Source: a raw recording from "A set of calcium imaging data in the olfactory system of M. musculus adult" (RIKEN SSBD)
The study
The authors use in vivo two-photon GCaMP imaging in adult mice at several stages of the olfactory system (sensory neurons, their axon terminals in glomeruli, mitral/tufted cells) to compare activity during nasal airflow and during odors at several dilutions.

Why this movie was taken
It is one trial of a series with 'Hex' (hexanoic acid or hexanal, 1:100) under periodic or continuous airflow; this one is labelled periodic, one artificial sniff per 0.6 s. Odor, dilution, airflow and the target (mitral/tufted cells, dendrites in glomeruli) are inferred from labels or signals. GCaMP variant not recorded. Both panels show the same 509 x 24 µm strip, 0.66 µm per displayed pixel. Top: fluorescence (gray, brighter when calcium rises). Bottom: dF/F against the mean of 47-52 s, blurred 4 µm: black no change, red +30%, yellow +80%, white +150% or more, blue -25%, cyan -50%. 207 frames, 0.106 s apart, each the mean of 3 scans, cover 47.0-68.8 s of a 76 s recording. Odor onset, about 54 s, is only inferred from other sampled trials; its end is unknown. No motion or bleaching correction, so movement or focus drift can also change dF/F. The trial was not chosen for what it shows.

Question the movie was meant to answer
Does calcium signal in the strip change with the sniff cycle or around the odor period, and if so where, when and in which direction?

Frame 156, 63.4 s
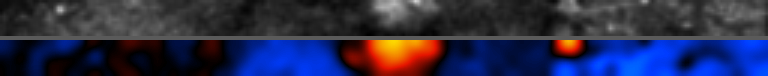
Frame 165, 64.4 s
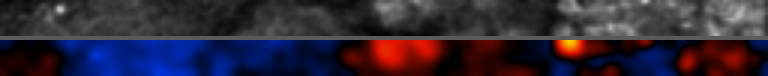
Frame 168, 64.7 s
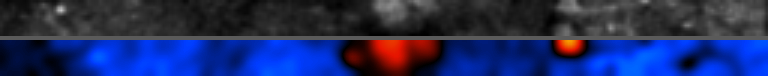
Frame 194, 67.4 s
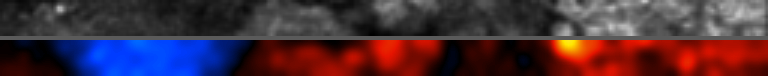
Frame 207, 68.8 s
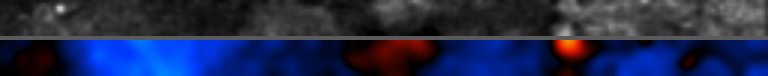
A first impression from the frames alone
The strongly driven slow glomerulus stays depressed and nearly unmodulated after odor while its neighbours recover. Seen: from 64.4 s it falls below its pre-odor mean and stays about 20–30% low to the end with little ripple. The adjoining tufts and bright neuropil regain air-driven peaks. The depression has the footprint of the earlier odor response. The central patch was also strongly excited but stays raised, so response strength alone does not predict the after-effect. Inference: its axons lost air sensitivity, or inhibition is confined to this glomerulus. If air drive was already lost when the phase flipped near 56.4 s, one cause would explain both the flip and the later silence.

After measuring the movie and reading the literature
One glomerulus goes quiet after strong odor
In two of two pulsed-air trials from what looks like one mouse, a glomerulus that had responded strongly and long to an odor stayed dim to the end of the clip and barely followed the air pulses, while other parts of the strip had their air rhythm back.

What could not be tested comes first: sensory terminals were not imaged, nothing was blocked, and the clip stops at 68.8 s. The cause is inferred, and everything concerns one glomerulus in what looks like one mouse.

Seen: before odor, the whole strip follows the 0.6 s air pulses. At odor end, about 61 s, most regions drop below rest, and the oval and bright neuropil regain level and rhythm within several seconds. One glomerulus responds about 2.5 s longer, then falls to roughly half its resting display intensity and stays there to the end. Its air-locked ripple falls to 0.24 and 0.27 of the pre-odor amplitude in 2 of 2 periodic trials. All 8 tiles inside it lie at 0.19-0.45; all 32 tiles to its right lie at 0.71 or more. When the oval and bright regions are similarly dim they keep their relative ripple, so the loss is more than dimming, although at the largest assumed detector offset the margin is small. Drift, focus and bleaching do not explain it.

Corrections to the first reader: a small ripple remains and grows. The middle region does not regain its level either. The patch stays raised only with pulsed air; under continuous flow it is depressed like the slow glomerulus. The phase flip during odor reverses afterwards and has a similar offset under continuous flow, where no air ripple existed to lose, so a single loss explaining both flip and silence is disfavoured. Neighbour signal in the small residue remains a caveat.

Continuous flow shows that the depression, seen in 4 of 4 trials, does not need air pulses. It also speaks against a simple strength rule: the trough here is shallower than in less excited regions, recovery has begun, and only late do the more excited columns remain more depressed (r -0.79, -0.69). In periodic trials this correlation is absent late and positive earlier. The strongly excited patch even gains ripple with pulsed air.

Best explanation, inferred: an after-effect of prolonged excitation in this glomerulus's receptor neurons or terminals, lowering tonic and air-locked drive together; local inhibition is the main rival. Nearest paper opened, PMC13066794, reports post-odor suppression of excited mouse glomeruli; PMC4585128 ties habituation to peripheral input. What may be new is the reduced response to plain air, in one glomerulus. The probable source paper, Iwata et al. 2017, was unavailable and may already plot it. Terminal imaging in this field, followed for a minute, would decide.

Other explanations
1. Inhibition confined to this glomerulus, sensory input intact: about 25%. For: sharp borders. Against: nothing decisive; untested.

2. The reader's 'one cause' (air drive lost at the phase flip and silent ever after): about 10%. Against: slow-minus-bright phase is +6/+9 degrees before, -115/-116 during odor, -19/-15 after, so the flip reverses; under continuous flow, with no prior air ripple, the odor offset is similar (-103, -106). The flip is more likely this glomerulus's odor-response timing. Caveat: the small residual ripple may contain neighbour signal from out of focus, which would fake a returned phase.

3. Focus, drift, bleaching, vessel change: about 5%. Against: alignment, texture, sharp functional outline, repeats. Not excluded: a vessel change with exactly this outline; there is no structural channel.

Outside this list: lingering odor saturating the cells is rejected, since fluorescence is below baseline.

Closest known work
Nearest opened: PMC13066794 (passages; iScience 2026). Same: M/T glomerular calcium imaging in mice; glomeruli excited by odor become suppressed after it. Differs: the passages I read do not test air-locked modulation. Left as possibly new: the ripple driven by plain air is reduced in one such glomerulus, more than its dimming predicts from neighbours.

PMC4585128 (passages): odor habituation of glomeruli after 30 s odor, attributed to reduced peripheral input; tests later odor responses over minutes, not air-locked signal over seconds.

PMC8059884 (passages): M/T suppression usually accompanies reduced glutamate; suppression there was scored from odor onset to 0.5 s after offset.

PMC13116878 (passages): resting glomerular activity partly airflow-driven and glomerulus-specific; no such post-odor loss in what I read.

PMC7378796 (passages): sniff-locked signals in sensory terminals and M/T cells; no post-odor loss in what I read.

Not opened, reference only: Connelly 2015 (odorant receptors underlie mechanosensitivity), Patterson 2013 (odor afterimage).

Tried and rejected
- Drift, focus, bleaching as the cause: rejected.
- Display clipping as the cause: rejected; 1st percentile after odor 0.024-0.029, median about 0.09.
- Excerpting and averaging: each frame is the mean of 3 scans (0.106 s), which slightly blunts a 0.6 s ripple but equally everywhere and before and after. A single optical plane with light smoothing can mix neighbour signal, which would add ripple, not remove it. The clip ends at 68.8 of 76 s, so 'stays depressed' means only about 5 s.
- Ripple loss as a mere consequence of dimming: disfavoured by similarly dim neighbours; weak at the largest assumed offset.
- Persistent loss starting at the phase flip: disfavoured.
- 'Response strength does not predict the after-effect': true in periodic trials, not late under continuous flow, where the patch is also depressed (-0.35, -0.33 at 67 s).
- 'More excited means deeper trough': rejected.

